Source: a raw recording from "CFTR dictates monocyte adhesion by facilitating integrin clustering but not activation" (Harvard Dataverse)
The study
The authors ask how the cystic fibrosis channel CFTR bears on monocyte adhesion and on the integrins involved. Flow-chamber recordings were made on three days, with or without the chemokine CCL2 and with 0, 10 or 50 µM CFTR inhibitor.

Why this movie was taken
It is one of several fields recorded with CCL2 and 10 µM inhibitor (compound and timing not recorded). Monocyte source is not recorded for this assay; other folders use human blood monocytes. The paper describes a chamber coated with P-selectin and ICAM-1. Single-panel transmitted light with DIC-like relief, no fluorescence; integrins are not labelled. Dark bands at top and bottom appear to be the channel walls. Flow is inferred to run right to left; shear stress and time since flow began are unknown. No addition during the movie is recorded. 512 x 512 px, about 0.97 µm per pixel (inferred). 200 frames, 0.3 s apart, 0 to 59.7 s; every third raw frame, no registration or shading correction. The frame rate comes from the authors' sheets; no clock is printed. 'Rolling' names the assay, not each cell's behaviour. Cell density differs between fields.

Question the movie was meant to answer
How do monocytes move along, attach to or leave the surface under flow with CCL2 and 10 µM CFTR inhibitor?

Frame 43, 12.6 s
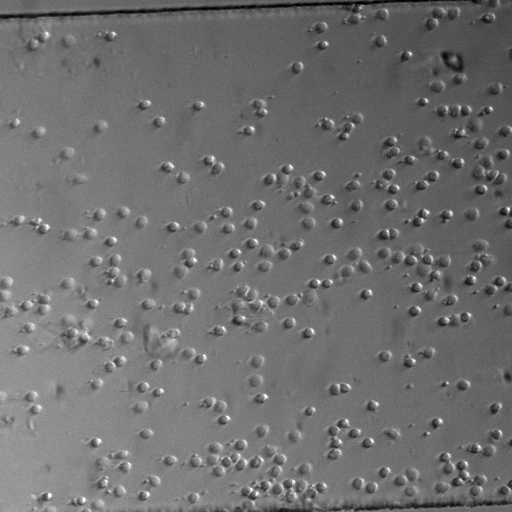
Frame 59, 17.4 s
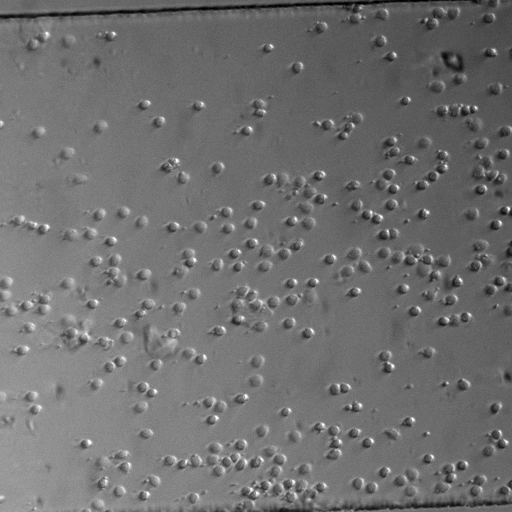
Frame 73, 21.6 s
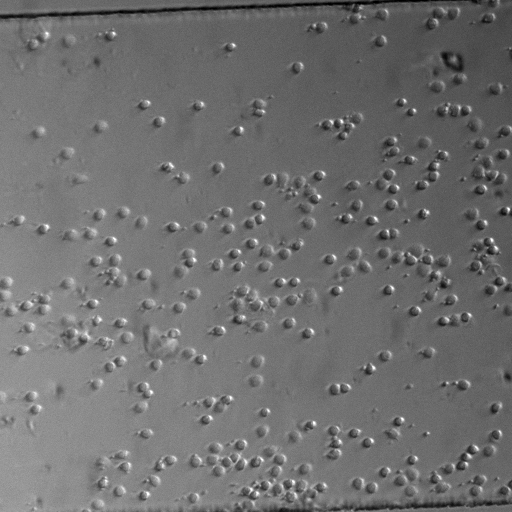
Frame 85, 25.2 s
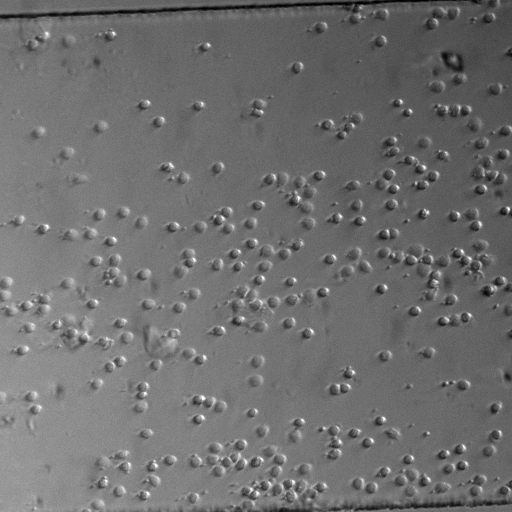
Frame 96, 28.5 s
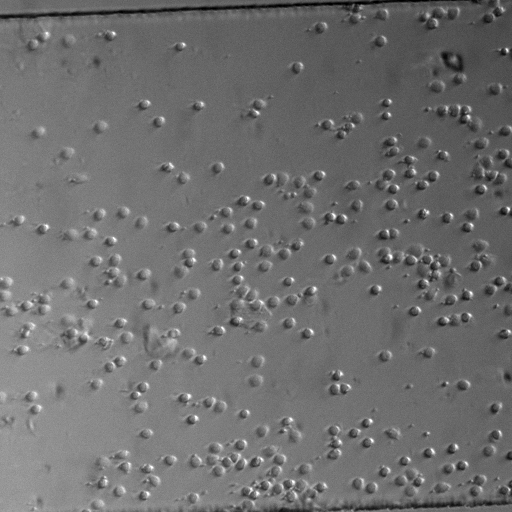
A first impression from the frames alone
Two different rollers slow at nearly the same bare spot about 20 s apart, then speed up again. Read from the close-ups, one compact monocyte drops from about 4 to 1.3 µm/s at 15.3-18.6 s, then covers about 14 µm by 20.4 s. A second on the same lane falls to about 0.6 µm/s at 33.9-39.0 s, within roughly 3-5 µm of the first spot, then resumes at about 4 µm/s. No held cell touches either. Chance bond number or integrin activation timed within each cell would not predict the same place. A shared place suggests a patch richer in P-selectin or ICAM-1, deposited adhesive material, or a local flow feature (inference). It also means a near-stop of about 5 s on open surface is reversible, longer than the pauses in the notes. The cap-shaped body passes beside the second cell near 37.5-39 s, but the slowing began earlier.

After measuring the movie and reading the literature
Two rolling cells slow at one spot, perhaps coincidence
Two white blood cells rolling along one line about 20 seconds apart slowed within about 2 micrometres of the same bare spot; only two cells crossed it and such slow stretches are ordinary, so a chance match is the likeliest reading, though one small sticky patch cannot be ruled out.

The test that would decide this, many cells crossing the exact spot or staining of the coating, cannot be run. Only two cells cross it, and a control in which I planted small sticky discs showed that my event test does not reliably detect rare patches. What follows is limited accordingly.

What is seen: two monocytes rolling along one lane slow at nearly the same place. Cell A falls from 3.1 to 1.4 µm/s at 15.3-18.6 s and leaves at 7.4. Cell B falls from 2.7 to 0.56 µm/s at 33.9-39 s and resumes at 2.6-3.8. The slowest points are about 2 µm apart, and the steps are plain in the raw kymograph. No held cell is within 21 px, and the cap-shaped body comes near only after B slowed. Keeping every third raw frame could not create this.

What does not follow is that a shared place points to the surface. Five distinct pairs of rollers in this movie re-cross a pause site in the open; one shares it, which is A and B, and four do not. From shifted positions, at least one match is expected about 24% of the time. Shifting one speed profile along the other matches as well in 18-26% of alignments, and two slowest places would lie within 2 px about 9% of the time, before allowing for the choice of lane.

A widespread surface pattern is not seen: slow places are not shared on average in this movie or in NA field 6, while planted smooth patterns comparable with the natural variation were recovered. In NA field 6, 31 of 163 same-place crossings pause, against 232 of 1113 shifted. That field has no CCL2 or inhibitor.

Against my reading: both exact passages slowed; the main movie leans towards sharing (2 of 9 crossings against 3 of 56), with an interval that includes zero; cells C and E2 also have slow places at x 365-366, 8-15 px away; field 4 leans the same way on very few crossings. C, 7-8 px to the side, crosses x=356 at its usual speed.

The pause length is not unique: four spells of at least 5 s with renewed rolling occur in this movie, though only one is in the open.

The nearest paper, PMC5349612, finds dwell varying tenfold on P-selectin and traces it to patches on the cell. Only the co-location would be new. Coincidence is likeliest, about 65%; one patch about 25%. The cause of either slowing is untested, and the source paper could not be opened.

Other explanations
Small fixed adhesive patch (rich in P-selectin or ICAM-1, or deposit, including material left by A), about 25%. For: 2 of 2 exact passages slow, within 2 µm; the main-movie excess leans this way; cell C slows to 1.12 µm/s at (366, 283) and E2 has a slow window at x=365 (y about 280), 8-15 px from the spot. Against: no visible mark; the chance rate is not small; C crosses x=356, 7-8 px to the side, at 3.62 µm/s, its median being 3.68, which limits the patch width but does not test the spot. It can be neither shown nor excluded with two passages. Material left by A would not explain why A itself slowed first.
Local flow feature or shelter from the broad cells, about 5%. Against: they are 22-28 px away, and C, which passes nearer, is not slowed at that x, though it did slow 10 px upstream.
Flow pulse, about 3%. Relative field speed was 0.61 and 0.75 in the two windows against 0.72 overall: no field-wide stop, but a slight dip in A's window goes the other way.
Cap-shaped body blocking B, <2%. B had slowed before it came near.
Tracking or averaging artefact, <2%. The slow steps are in the raw kymograph. Keeping every third raw frame can hide short jumps but cannot create a 3-5 s slowing.

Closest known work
Nearest: PMC5349612 (opened), HL-60 cells rolling on P-selectin. Same: dwell time along the path varies by more than tenfold, with slow stretches that end. Differs: it traces these to patches on the cell's own surface repeating each rotation, and PSGL-1 beads roll uniformly; it does not test two cells at one place. Left as new: only the co-location of one pair, which is not beyond chance.
PMC4928115 (opened): neutrophils on P-selectin jump forward when a load-bearing tether breaks, loosely like A's fast release. Differs: mouse cells, 10 dyn/cm2, labelled membrane; no tether is resolved here.
PMC3110418 (opened): printed P-selectin patterns steer rolling HL-60 cells, so substrate layout can direct rolling; there the pattern is deliberate.
PMC3656870 (abstract only): THP-1 arrest by anchored tethers on VCAM-1.

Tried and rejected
1) First tracking of the named cells crashed on a seed; fixed in a check.
2) Pair correlation of dwell by lateral distance: no peak at zero lag, but most movies too small; power controls added. A planted field of SD 0.3 was detected in NA field 6 but not in the main movie; CCL2 field 1 detected only the stronger fields.
3) Sparse-patch positive control failed in NA field 6 at all three densities and in the main movie at two of three; my earlier count of '0 of 4 movies' as evidence against patches was therefore withdrawn.
4) A negative value at |dy| 3-6 px in NA field 6, -0.17 [-0.27, -0.05], predicted by no rival and one of many bins; unexplained.
5) Field 4 leaned towards shared places (3 of 5 crossings against 16 of 35 shifted and 2 of 13 lateral); far too few.
6) Before/after median images for a residue: none seen.
7) Silhouette extent as evidence of a tether on A: inconclusive.
8) Not possible here: raw 10 frames/s tracks, ligand staining, more passages over the spot.

